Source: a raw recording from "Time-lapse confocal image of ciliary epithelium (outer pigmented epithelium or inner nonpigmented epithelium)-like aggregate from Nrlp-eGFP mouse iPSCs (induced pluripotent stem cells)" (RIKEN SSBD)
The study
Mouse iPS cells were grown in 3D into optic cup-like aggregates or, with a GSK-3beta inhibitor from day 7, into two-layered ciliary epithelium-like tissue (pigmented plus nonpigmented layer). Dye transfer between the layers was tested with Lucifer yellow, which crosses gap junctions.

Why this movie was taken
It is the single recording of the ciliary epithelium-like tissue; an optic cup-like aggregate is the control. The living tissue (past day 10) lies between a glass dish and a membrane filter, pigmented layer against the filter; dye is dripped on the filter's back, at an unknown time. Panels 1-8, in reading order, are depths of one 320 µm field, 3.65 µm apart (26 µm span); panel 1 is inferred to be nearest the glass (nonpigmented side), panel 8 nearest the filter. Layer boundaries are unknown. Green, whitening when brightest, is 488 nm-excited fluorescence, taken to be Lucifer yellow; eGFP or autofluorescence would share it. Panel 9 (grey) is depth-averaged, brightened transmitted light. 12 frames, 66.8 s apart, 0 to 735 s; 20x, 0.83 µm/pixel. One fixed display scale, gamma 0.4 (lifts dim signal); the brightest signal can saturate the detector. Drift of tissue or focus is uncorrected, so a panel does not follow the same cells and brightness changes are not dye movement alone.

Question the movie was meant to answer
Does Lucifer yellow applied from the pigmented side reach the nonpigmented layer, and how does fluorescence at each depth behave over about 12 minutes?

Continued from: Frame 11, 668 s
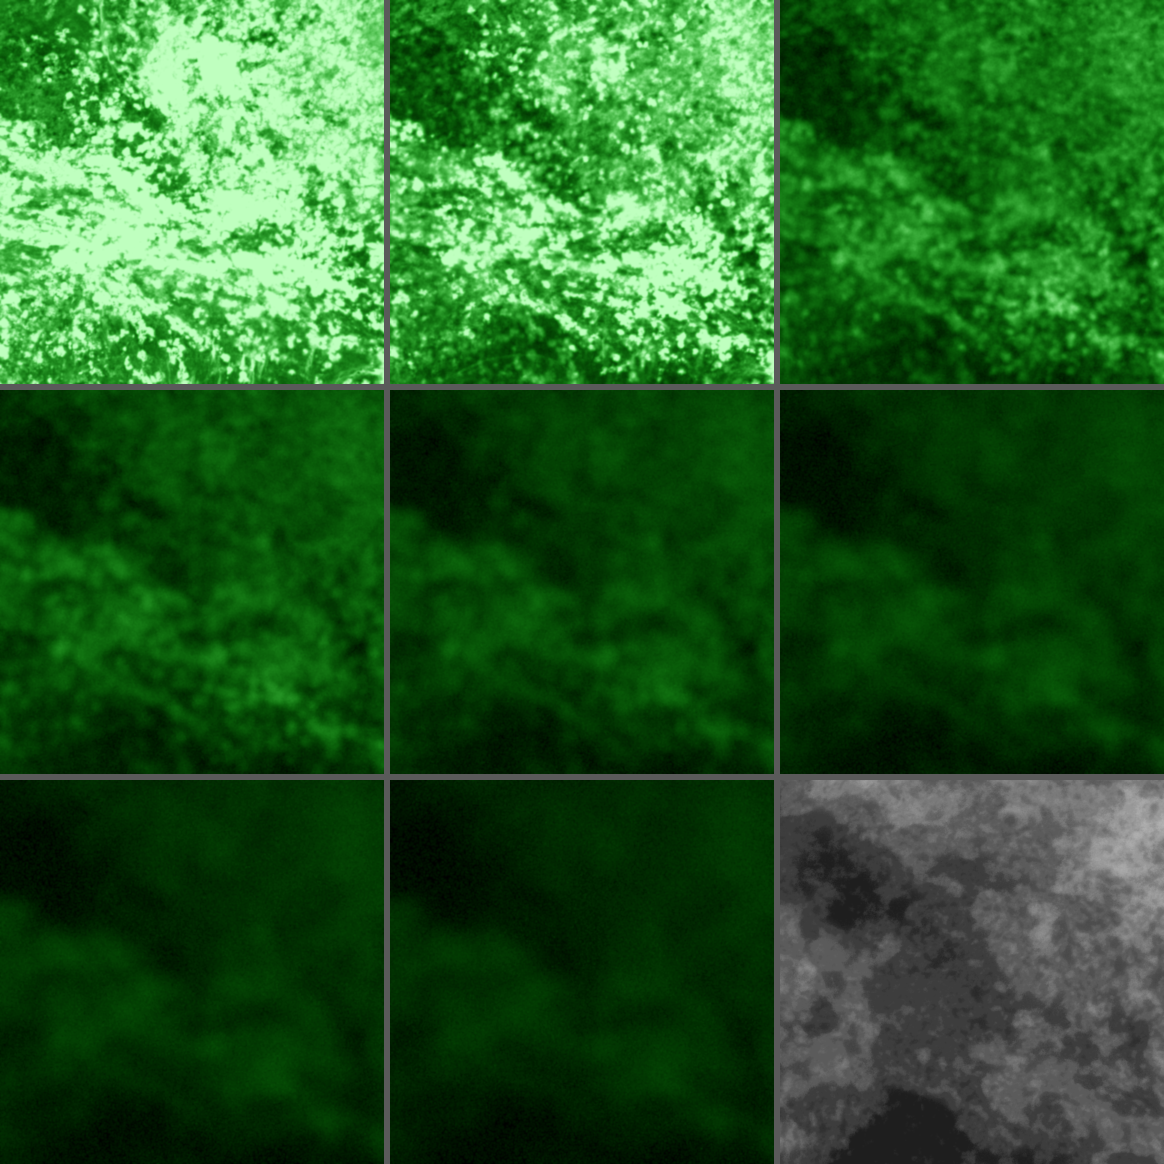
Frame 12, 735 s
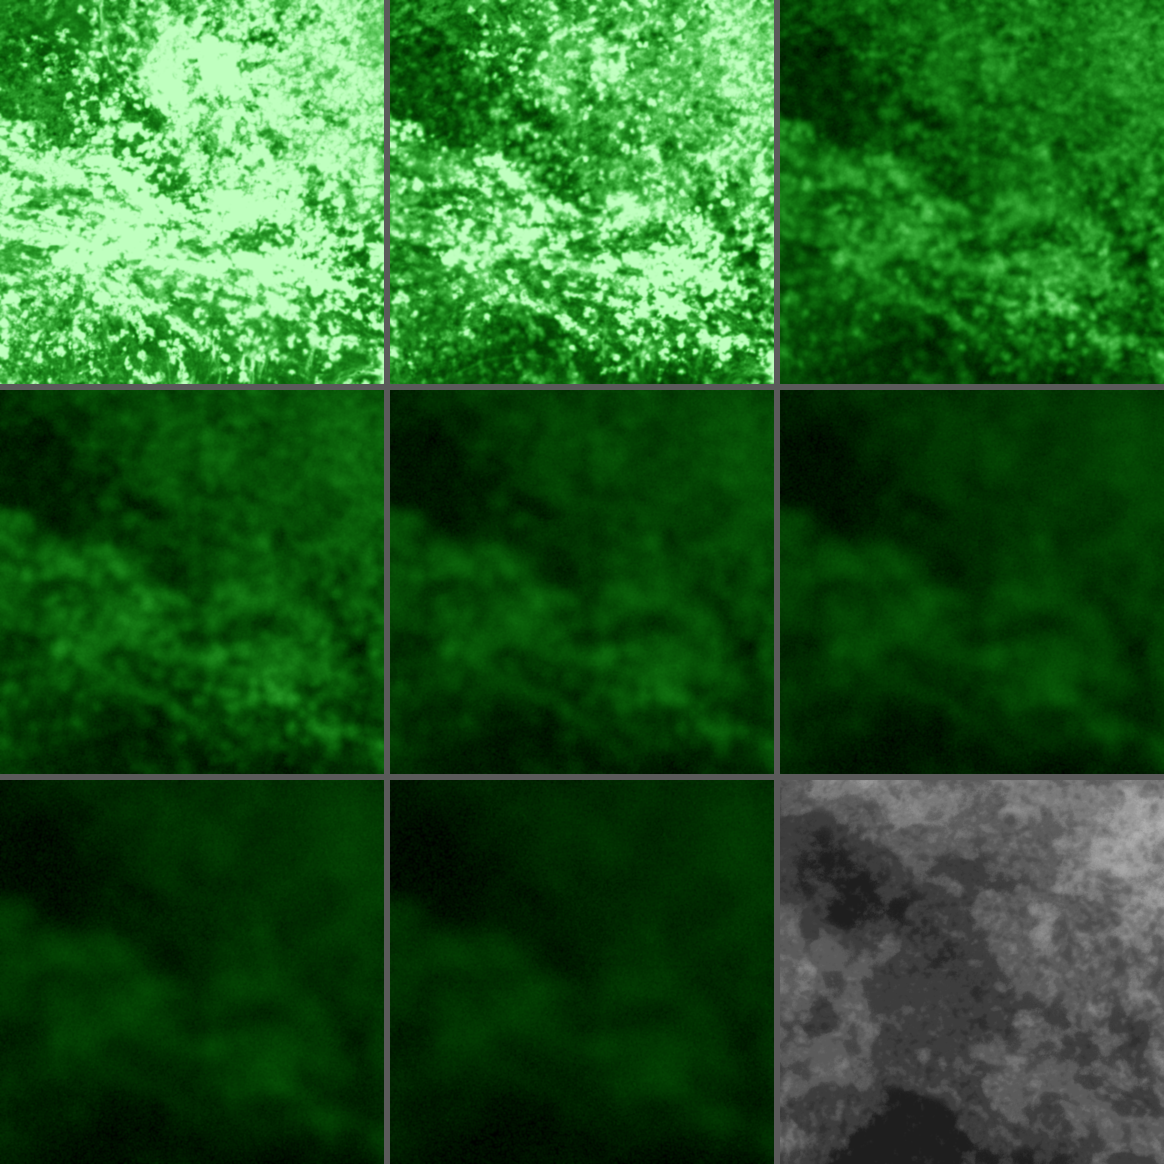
Cells on the presumed nonpigmented side keep their fluorescence: panel 1 is unchanged and panels 2-3 slip by nearly 3%, the first small loss since the burst, from bleaching or dye leaving. Cell bodies and dark gaps match in panels 1-2, deeper planes lose 1-2% at most, and unchanged transmitted light shows the tissue is still. Dye entry and loss may balance, or supply may have ended with the dye retained in cells.

Over the whole movie, fluorescence rose fast in the first minutes, slowed without reaching a plateau nearest the glass, then doubled within tens of seconds around 535 s and levelled off. This supports Lucifer yellow reaching the nonpigmented side. It shows no front crossing from the pigmented side, but with eight depths scanned in turn over a minute, a fast front could have been missed. The optic cup-like control shows only structureless haze in panels 1-6, which rises within its first minute and then fades slowly, with no filled cells, so cell filling is special to this preparation; but the control was sampled over a much deeper range and near the noise floor. A gap-junction blocker, or a dextran too large for the channels, would help separate gap junctions from leakage followed by uptake.

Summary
In the eye's ciliary epithelium, gap junctions let pigmented cells pass ions to nonpigmented cells, which secrete aqueous humour (PMC10051954). Lucifer yellow tests whether this iPS-derived tissue has such a route.

At 0 s cells were already weakly fluorescent, clearest in panels 2-6. By 67 s every depth had brightened, about ninefold in panel 1 and 1.2- to 1.4-fold in panels 6-8. Panels 1-5 fit one shared filling that began within seconds of the recording and slowed over about 2 minutes; their unequal gains largely reflect scanning panel 1 first. Panels 1-4 went on gaining together to 267 s, while panels 6-8 levelled and then dimmed. From 267 to 401 s the tissue sheared, with pigment-dense tissue probably sliding into the field and then partly rebounding. From 334 to 535 s deeper-lying cells appeared in shallower planes, through tissue movement or focus drift.

At 468 s transmitted light fell by about 18% everywhere, and around 535 s fluorescence doubled at all depths within tens of seconds. It then levelled off and held to 735 s, although saturation hides the brightest cells. Most likely Lucifer yellow entered and was retained.

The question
Partly answered. Lucifer yellow very probably reaches cells on the presumed nonpigmented side: panel 1 brightens from 0 to 267 s while its cells keep their positions. Middle depths gain less, and panels 6-8 rise only in the first minute. After 267 s the depth shift means panels no longer show the original cells.

The optic cup-like control, imaged at coarser, mostly deeper spacing, shows no filled cells in panels 1-6, only faint haze. Cell filling therefore distinguishes this preparation, but the depths are not matched.

The route is not shown. Dye could cross gap junctions, or leak between or around cells and then be taken up. No front was seen, but sequential scanning could miss a fast one. Layer identity, application time and pre-dye fluorescence are unknown.

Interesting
1. The doubling around 535 s follows a field-wide fall in transmitted light. Fresh dye or fluid above the filter, a barrier breach, or dye reaching the glass side could cause it. Unchanged transmitted light between 468 and 535 s and unchanged image grain argue against laser power or detector gain. Confidence is moderate that dye did it, low in the cause. Logged dye additions, a large dextran of another colour and held focus would separate these.

2. Very bright, discrete cells lie beside dim ones in panels 1-2 from 535 s. They could be better coupled, or damaged and dye-permeable. The mosaic is clear; its cause is uncertain. A dead-cell stain, connexin43 staining and a gap-junction blocker would test this.

3. The tissue sheared from 267 to 401 s, before the surge. In porcine nonpigmented cells, 1-10 minutes of stretch opens connexin hemichannels through TRPV4 and admits dye (PMC9865367), and such hemichannels lie on the face that here would meet the glass. Confidence is good that the tissue moved, low that it caused dye entry. Gentle compression with and without Gap 27, a TRPV4 antagonist and a myosin inhibitor would test this and separate passive folding from contraction.

